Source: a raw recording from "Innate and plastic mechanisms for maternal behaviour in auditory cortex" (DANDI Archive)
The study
The authors image calcium in excitatory or inhibitory neurons of the auditory cortex of female mice while playing tones, recorded pup distress calls, and calls morphed to be faster or slower. They ask how much of the cortex's sensitivity to pup calls is innate and how pup experience and oxytocin shape it.

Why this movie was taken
It is one of many recordings of inhibitory neurons made at baseline and around co-housing with a mother and litter. This one is the baseline of a pup-naive virgin female (C57BL/6). Pup calls with changed intervals between syllables were played; the label names calls 71b and p26, both listed as prototypes, but sound times are not stored. One grey panel, in vivo two-photon imaging; a cell brightens as calcium rises. The indicator is not named. The clip covers 58.62 s (230 frames, about 3.9 per second) from raw frames 464-697 of 820. Each frame is a running mean of 5 frames (1.3 s) with slight smoothing, so brief changes are blurred in time; fine flicker is photon noise. Contrast is fixed; motion and bleaching are uncorrected. Scale not recorded; the picture may be rotated or mirrored. Nobody chose the clip for its content, so it may be uneventful.

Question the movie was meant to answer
Do inhibitory neurons of a pup-naive female change in brightness while tempo-morphed pup calls are played, and if so which cells and when?

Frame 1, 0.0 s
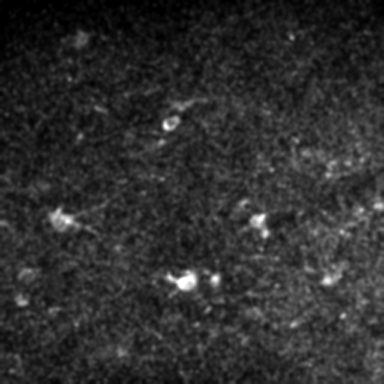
Inhibitory interneurons of this virgin female's auditory cortex are scattered through a dense neuropil, each loaded with a calcium indicator. Interneurons are a minority of cortical neurons, which fits the handful of bright somata separated by wide dim tissue, where unlabelled excitatory cells presumably lie. From other work, sound reaches them through thalamic and local excitatory synapses; spikes open voltage-gated calcium channels, and their GABA release sets the gain and timing of neighbouring pyramidal cells. The experiment probes whether pup calls with altered syllable intervals engage this inhibition before any pup experience.

At this moment calcium signal is uneven across the population. The brightest soma, in the lower middle with a thick process, has a small bright neighbour, either a small cell or a cut through a dendrite. An irregular soma on the left extends two thin dendrites, and a paired bright body lies right of centre. One upper cell is a ring around a dark nucleus, as expected of a healthy neuron whose indicator stays in the cytoplasm. Fine puncta in the right-hand neuropil are probably dendrites and axons crossing the plane. One frame cannot separate high calcium from strong indicator expression, so this is only a baseline; activity must show as change.

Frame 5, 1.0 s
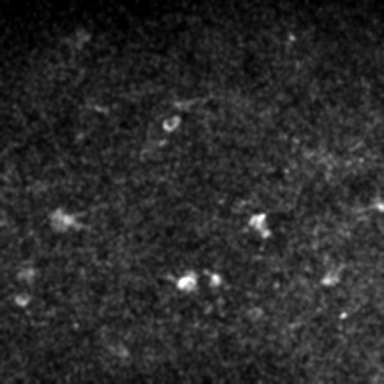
Several interneurons and the neuropil are probably clearing calcium after a shared bout that peaked as the clip began. The left interneuron and the brightest soma peak at about 0.3 s, then lose roughly a quarter and a fifth of their signal by 1.0 s. The thick process of the brightest soma loses over 40%, the left cell's thin dendrites fade, and the right-hand neuropil sinks with them. Thin processes, with much membrane for little volume, are expected to empty of calcium faster than somata.

Not every cell follows. The paired body and the small neighbour stay bright and the small lower-left cell gains slightly, so the decline is not simply a loss of light. Movement through the focal plane is the main rival, but the fine texture of the neuropil stays in place, and in other work somata change relatively little with displacements of a few micrometres, unlike small neuronal processes [PMC7318612]. The neurites are therefore less certain than the somata.

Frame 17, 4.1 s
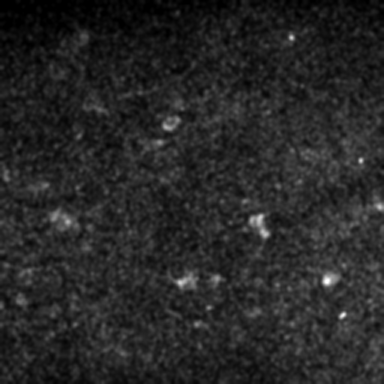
The brightest soma probably fires a second, shorter bout and then clears its calcium. Its signal falls to a low at 1.8 s, recovers by about a third with its thick process by 2.8 s, and drops to little more than half of that by 4.1 s. The neuropil rises and falls with it, peaking near 2.3 s, and the left interneuron makes a smaller bump near 3 s. Shared excitatory drive would explain this grouping. The small neighbour is high until 3.1 s and then falls alongside the soma.

The soma looks ragged once dim, as expected when a faint resting signal approaches the photon noise; an active cell and its processes stand out, and a quiet one breaks up. The lower-right interneuron moves the other way, gaining about 15% as the brightest soma fades, and a small bright point near the upper right also rises. Different interneurons therefore lead at different moments. Without sound times, none of these rises can be tied to pup calls.

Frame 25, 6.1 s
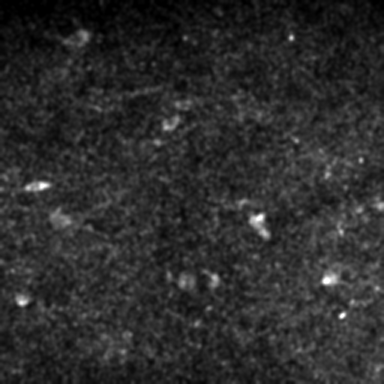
A second group of interneurons probably fires here while the earlier leaders stay quiet. The spindle-shaped cell above the left interneuron begins to brighten near 5.3 s and is about two and a half times its earlier signal by 6.1 s, keeping its place and outline. The small lower-left cell doubles, the lower-right cell climbs to its highest level so far, and the paired body and the neuropil rise with them. Simultaneous gains in separated cells and their surroundings fit a shared volley of excitation that loads calcium during spikes.

The brightest soma fades to a pale, divided disc by 5.4 s and the left interneuron stays near its own low, so this volley does not recruit the whole population. Interneurons of different classes, or cells tuned to different inputs, could split in this way, although the movie does not identify either. A cell sliding into focus could mimic one of these rises, but the neuropil texture keeps its pattern. No sound time is available to link the volley to a call.

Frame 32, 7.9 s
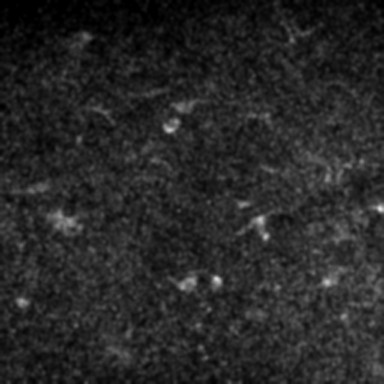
The second group of interneurons is probably clearing its calcium. The spindle cell peaks at 6.7 s, falls about halfway in the next half second and is a faint streak by 7.9 s. The small lower-left cell peaks at 6.4 s, and it, the lower-right cell and the paired body decline over the same period. This is a plausible course for calcium being pumped out while the indicator releases it, with the averaging rounding the peak and the fall. The whole event, a little over two seconds long, supports the spindle cell as a real firing candidate.

The brightest soma recovers slightly from its low and regains a thin process, while its small neighbour peaks near 7.2 s and stays fairly bright. Cells therefore keep exchanging the lead. Near the upper right, a bright point dims as a forked neurite appears beside it; these may be two processes with separate calcium signals, although so thin a structure could also cross focus. No response to pup calls can be claimed.

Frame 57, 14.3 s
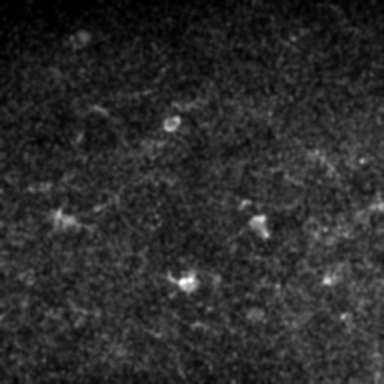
The left interneuron and the brightest soma probably fire together near 9.4 s, the first clear joint bout after the opening. Both gain about 70% between 7.9 and 9.5 s and extend their processes, and a small spot above the paired body flares slightly earlier, at 8.4-9.5 s. Both cells then fade; the left interneuron is back near its low by 13.3 s. A rise and slower fall shared by distant cells fit common excitatory input followed by calcium clearance.

The brightest soma starts again from about 13.1 s and has gained nearly half by 14.3 s, while the left interneuron only begins to follow. Their coupling is thus loose, as expected if each also receives private input. The small neighbour fades to a trace by 12.3 s and remains weak as the soma rises, so the two do not share one signal. The ring cell keeps its rim throughout. Without sound times, neither bout can be tied to pup calls.

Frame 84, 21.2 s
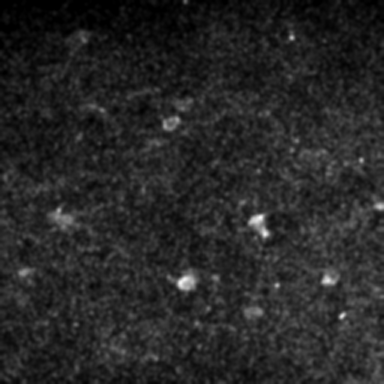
The brightest soma probably fires repeatedly here, holding high calcium for more than five seconds. It is near the display ceiling from 14.8 to 20.5 s with its thick process filled, apart from a slight dip near 18 s, and by 21.2 s is a dimmer rounded body. Such a plateau fits spiking that renews calcium faster than pumps remove it, although clipping hides any finer structure.

The wider circuit joins at the start but does not hold. The upper ring cell brightens by over a third to a sharp peak at 15.1-15.4 s, as the neuropil surges and the paired body peaks. The ring cell falls by 17 s and rises again near 18 s; the paired body has further peaks near 17.5 and 20 s; the left interneuron peaks near 19.2 s and a lower-left cell near 19.5 s. One surge of input is therefore followed by cells firing on separate schedules. Sound times are missing, so pup calls cannot be distinguished from spontaneous or state-related drive.

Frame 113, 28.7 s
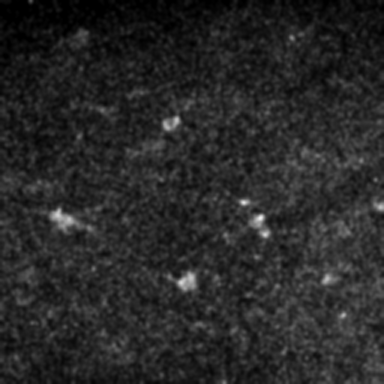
The brightest soma and the left interneuron probably fire in a second overlapping bout. The brightest soma fades to a low near 23 s, then rises by about 60% to peaks near 26.1 and 27.6 s. The left interneuron starts from a low near 24 s, peaks with thin dendrites by about 27.6 s and outlasts it. The small spot above the paired body flares at 27.6-28.4 s, again alongside the left cell, as it did around 9 s. A recurring partnership fits common input, or a process of that cell or of a partner cell passing through the plane.

The ring cell also rises near 27.6 s, and the small neighbour makes a modest bump near 26 s, whereas the lower-right cell is weak then, so recruitment is selective. A beaded neurite in the right-hand neuropil brightens briefly near 23.3 s, when both leading somata are quiet, and fades by 26 s. It could be a dendrite or axon of a cell outside the plane. Pup calls cannot be assigned as the cause.

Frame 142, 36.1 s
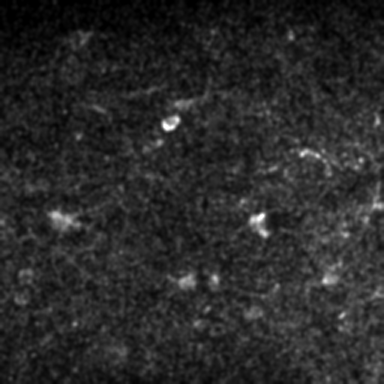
Different interneurons now take turns, so inhibition probably passes between cells instead of rising as one. The small neighbour of the brightest soma more than doubles to a peak near 31.2 s while that soma gains little. The paired body rises at 32-33.5 s, and the left interneuron with the spot above the paired body at about 33.8 s. The upper ring cell is weakest near 33.3 s, then climbs by about 70% to its peak at 36.1 s. Each rise lasts a second or two, as expected for short bouts of spikes blurred by averaging and slow clearance.

As the ring cell peaks, a curved, beaded neurite appears in the right-hand neuropil, fine processes stand out and the two lower-left cells show as pale rings. A burst of local input could load all of these, because added calcium makes thin processes and cytoplasmic rims visible against the background. The left cell and spot pair for a third time. None of these bouts can be assigned to pup calls.

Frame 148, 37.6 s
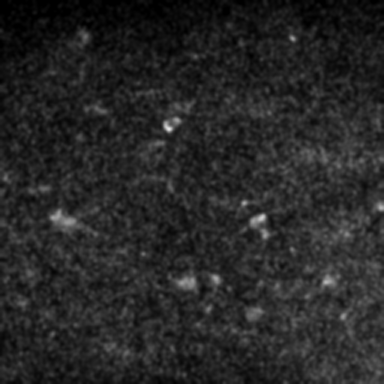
The ring cell and the neurites that brightened with it are probably clearing calcium. The ring cell loses about a fifth of its signal between 36.1 and 37.6 s while its nucleus stays visible. The curved, beaded neurite fades steadily and merges into the neuropil by 37.4 s, the two pale lower-left rings dim, and the right-hand neuropil sinks. A smooth decline over more than a second fits pumps removing calcium once spiking stops, although the averaging would also stretch a sharper end.

The paired body keeps its signal to about 36.9 s and then falls by roughly a quarter, so it belongs to the same or a slightly later bout. The left interneuron also drifts down, and the brightest soma and its small neighbour change little, which leaves the circuit near a quiet point. The exception is the small bright point near the upper right, which rises briefly around 36.9 s. No interneuron shows a new rise that could be called a response.

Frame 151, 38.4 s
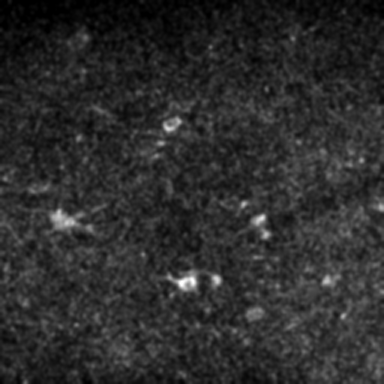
The brightest soma, its small neighbour and the left interneuron probably begin a joint bout, riding on a surge of activity through the neuropil. In under a second the brightest soma gains about three quarters, the left interneuron about 40% and the neighbour about a third. The neuropil brightens across most of the field at the same time. A rise with the shapes of whole cells and their processes, and little loss anywhere, fits a shared volley of excitation better than a change of depth, which would trade some structures for others.

The thick process of the brightest soma returns and a darker centre, probably its nucleus, appears within a bright rim. Calcium entry would itself expose the nucleus if the indicator stays mainly in the cytoplasm. A faint arch now seems to bridge the soma and its neighbour, so they may be connected, though overlap is possible. A neurite just below the ring cell starts to brighten, but the ring cell and the lower-right cell do not join. No pup-call response can be assigned.

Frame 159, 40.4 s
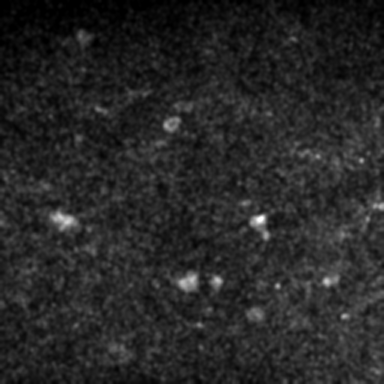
The joint bout peaks and is probably followed by calcium clearance. The brightest soma and its neighbour peak at about 38.9 s and the left interneuron near 39.2 s, as the neuropil reaches its own crest and falls within about a second. By 40.4 s the brightest soma has lost about a third of its peak signal, its thick process has shrunk, and its dark centre is no longer distinct. The left soma declines less, but its dendrites vanish. Thin dendrites are expected to clear calcium sooner than a soma, so the loss of processes needs no change of depth.

A short segment of neurite below the ring cell flares to almost three times its resting signal at 38.9-39.4 s and is nearly gone by 40.4 s, while the ring cell itself stays low. This fits local calcium in a dendrite or axon of another cell, perhaps shorter than the averaged trace suggests. The paired body rises as the others peak and stays high as they fall, so it probably fires on a later schedule. No pup-call response can be assigned.

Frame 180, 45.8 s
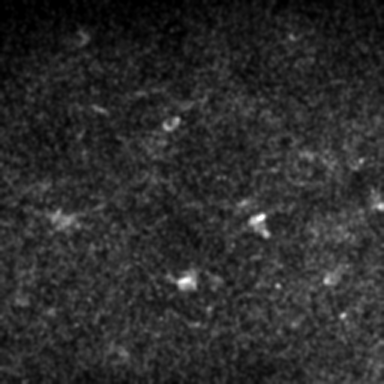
The left interneuron, the brightest soma and the spot above the paired body probably share another bout near 42.5 s. The left cell rises by more than half from a low near 41.3 s, the spot becomes a compact bright point, and the brightest soma gains about a third; all three are low again by 44.0 s. The ring cell makes a smaller rise with them. A beaded neurite in the right-hand neuropil peaks about half a second earlier, at 42.0 s, perhaps a branch of a cell outside the plane that receives the same drive. This is the fourth pairing of the left cell and the spot, which favours a shared input or a direct connection.

The small neighbour does the opposite, sinking to a very low level by 44.0 s, so it cannot simply mirror the brightest soma. The paired body stays bright throughout, from sustained calcium or strong expression. After 44.0 s the brightest soma climbs again while the left cell waits. No pup-call response can be assigned.

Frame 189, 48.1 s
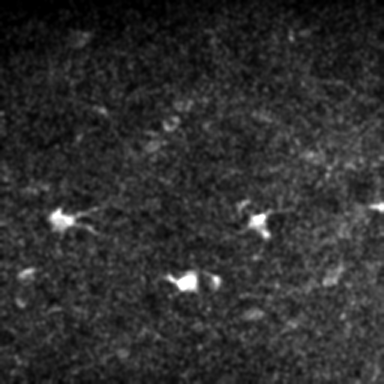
The brightest soma and the left interneuron enter their strongest joint bout so far, and much of the surrounding tissue joins. The brightest soma is halfway up by about 46.3 s, then reaches the display ceiling. The left cell follows about half a second later and doubles its signal, extending two dendrites. The upper of the two lower-left cells rises with it, a process at the right edge brightens strongly, and the neuropil swells, most on the right. A rise sustained for over a second fits repeated spiking under strong shared excitation, or a change of arousal; in visual cortex, several interneuron classes raise their activity with locomotion [PMC5030095].

Recruitment is still selective. The ring cell sinks, and the lower-right cell peaks briefly near 46.8 s and then fades while the others climb. The paired body gains fine processes, as expected when calcium fills dendrites. The small neighbour starts late, brightening from about 47.8 s, and the faint arch to the soma returns with it. No pup-call response can be assigned.

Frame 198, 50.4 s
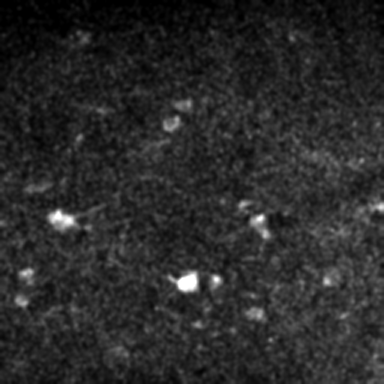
The joint bout spreads to late interneurons as the first-recruited tissue begins to quieten. The brightest soma stays at the display ceiling to 50.4 s, so it probably keeps firing, and the left interneuron peaks near 49.1 s. The small neighbour reaches its brightest level of the movie so far at about 49.1 s. A cell just above the ring cell, faint until now, nearly doubles by 49.4-49.7 s, and the lower of the two lower-left cells and the spindle cell follow at about 49.7 s. This order, over roughly three seconds from the first soma, looks like staggered recruitment and not a single step.

The right-hand neuropil and the bright edge process fall from about 49 s, and the paired body dims by 50.2 s, so input to that region is probably waning first. The lower-right cell loses its upward process and becomes compact, as its dendrite presumably empties. The spindle and lower-left cells also fired together around 6 s, when the brightest soma was quiet, so the two groups can act separately or together. No pup-call response can be assigned.

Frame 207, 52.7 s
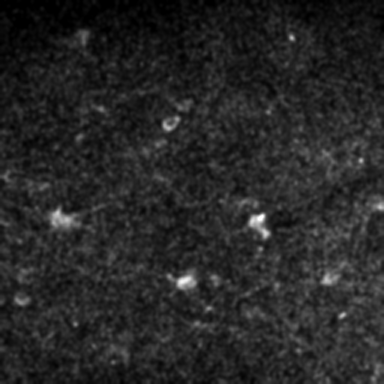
The widespread bout is ending, and most of the cells it recruited are probably clearing calcium together. The brightest soma leaves the display ceiling at about 51.2 s and has lost roughly 40% of its signal by 52.7 s, keeping a short process. The left interneuron fades over the same two seconds and retains a thin upper dendrite. The small neighbour, the cell above the ring cell, both lower-left cells, the spindle cell and the pale disc decline too, and the neuropil, which fell first, is close to its low by 51.2 s. Neuropil leading and somata lagging fits synaptic drive stopping before somatic calcium is removed.

The paired body and the lower-right cell run against this trend, gaining about a quarter and a fifth around 52 s, so inhibition does not fall uniformly. Their return while others clear would fit release from inhibition by their neighbours, but that is a guess, since separate excitation would look the same. The ring cell is little changed. No pup-call response can be assigned.

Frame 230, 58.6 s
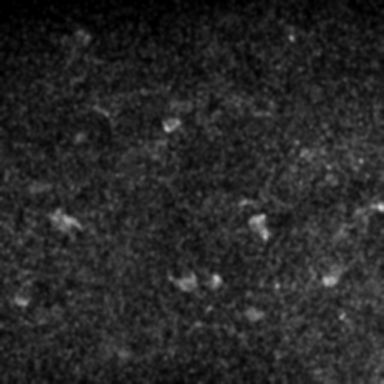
The left interneuron and the brightest soma probably share one more short bout before settling. Both reach a low near 54 s, gain roughly 40-50% together by 55.8 s with their processes, and fall to about their weakest levels by 58.4 s. The rise is smaller than the one before, and the neuropil stirs only weakly, so fewer inputs or fewer spikes are probably involved. The paired body and the small bright point near the upper right also recover near 55.8 s.

The ending shifts to other cells. The lower-right interneuron peaks near 57.6 s. From about 57 s the small neighbour and the lower of the two lower-left cells rise while the brightest soma fades to a pale, uneven cup. Their opposite course argues that the neighbour is not simply a passive part of that soma; it may be a separate cell or a dendrite with its own calcium signal, and the faint arch between them does not decide this. Joint but selective inhibitory activity is likely, yet no pup-call response can be assigned.

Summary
Auditory cortical interneurons turn synaptic drive into spikes. Calcium then enters through voltage-gated channels and is pumped out, while GABA release restrains neighbouring cells; this circuit is known from other work. Here scattered interneurons brightened and faded in bouts lasting from one to more than five seconds, often with the neuropil. The brightest soma and the left interneuron shared bouts near 0.3, 9.4, 27, 39, 42.5, 47-50 and 55.8 s, and the brightest soma alone held a plateau at 15-20 s. A second group (spindle, lower-left and lower-right cells) rose at about 6 s while those two were quiet. The ring cell peaked at 15.4 and 36.1 s. The bout at 46-51 s was the widest: it began with the brightest soma and the left cell and recruited the small neighbour, the cell above the ring cell, the lower-left cells and the spindle cell over about three seconds, while the ring cell stayed low. The neuropil's fine texture and the positions of cells stayed stable, so large or lasting shifts of the focal plane are unlikely, and most of these changes are probably calcium. Very brief or small movements, which matter most for thin neurites, cannot be excluded.

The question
The movie answers this partly. Inhibitory neurons do change in brightness. The strongest cases are the brightest soma (9.4, 15-20, 26-28, 39, 46-51 s), the left interneuron (9.4, 27-28, 39, 42.5, 47-50 s), the spindle and lower-left cells (6-7 s and about 49.7 s) and the ring cell (15.4, 36.1 s). The brightest soma's two long plateaus reach the display ceiling, so their true height is hidden. Whether pup calls caused any of this is not answered, because sound times are missing. The movie cannot separate a call response from spontaneous or state-related firing, nor show that cells were unresponsive.

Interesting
1. The brightest soma and left interneuron, although far apart, rose and fell together (correlation 0.74 over the clip, still 0.65 after removing the neuropil signal). They may share excitatory drive or arousal modulation; in visual cortex several interneuron classes increase their activity with locomotion [PMC5030095]. Confidence is moderate that the pairing is real and low about its cause. Pupil or running records, a calcium-independent marker and sound times would test it.

2. The brightest soma and its small neighbour appeared joined by a faint arch (38.4 s, 48-49 s), yet often diverged: the neighbour doubled at 31.2 s with little change in the soma, was faint at 44.0 s, and was the brighter of the two at 58.6 s. It could be a dendrite with local calcium signals, or a separate cell. Confidence is low. A z-stack would settle the anatomy; fast imaging at several depths would test independence.

3. Larger neuropil surges came at about 6, 15, 27, 39 and 49 s, a loose spacing near 10-11 s. A pup-naive female in another recording of tempo-morphed calls shows a much clearer 10 s rhythm, so a repeating stimulus is one possible cause. Confidence is low: this clip holds fewer than six cycles, other surges fall between them, and spontaneous rhythms would look alike. The stimulus log would decide it.

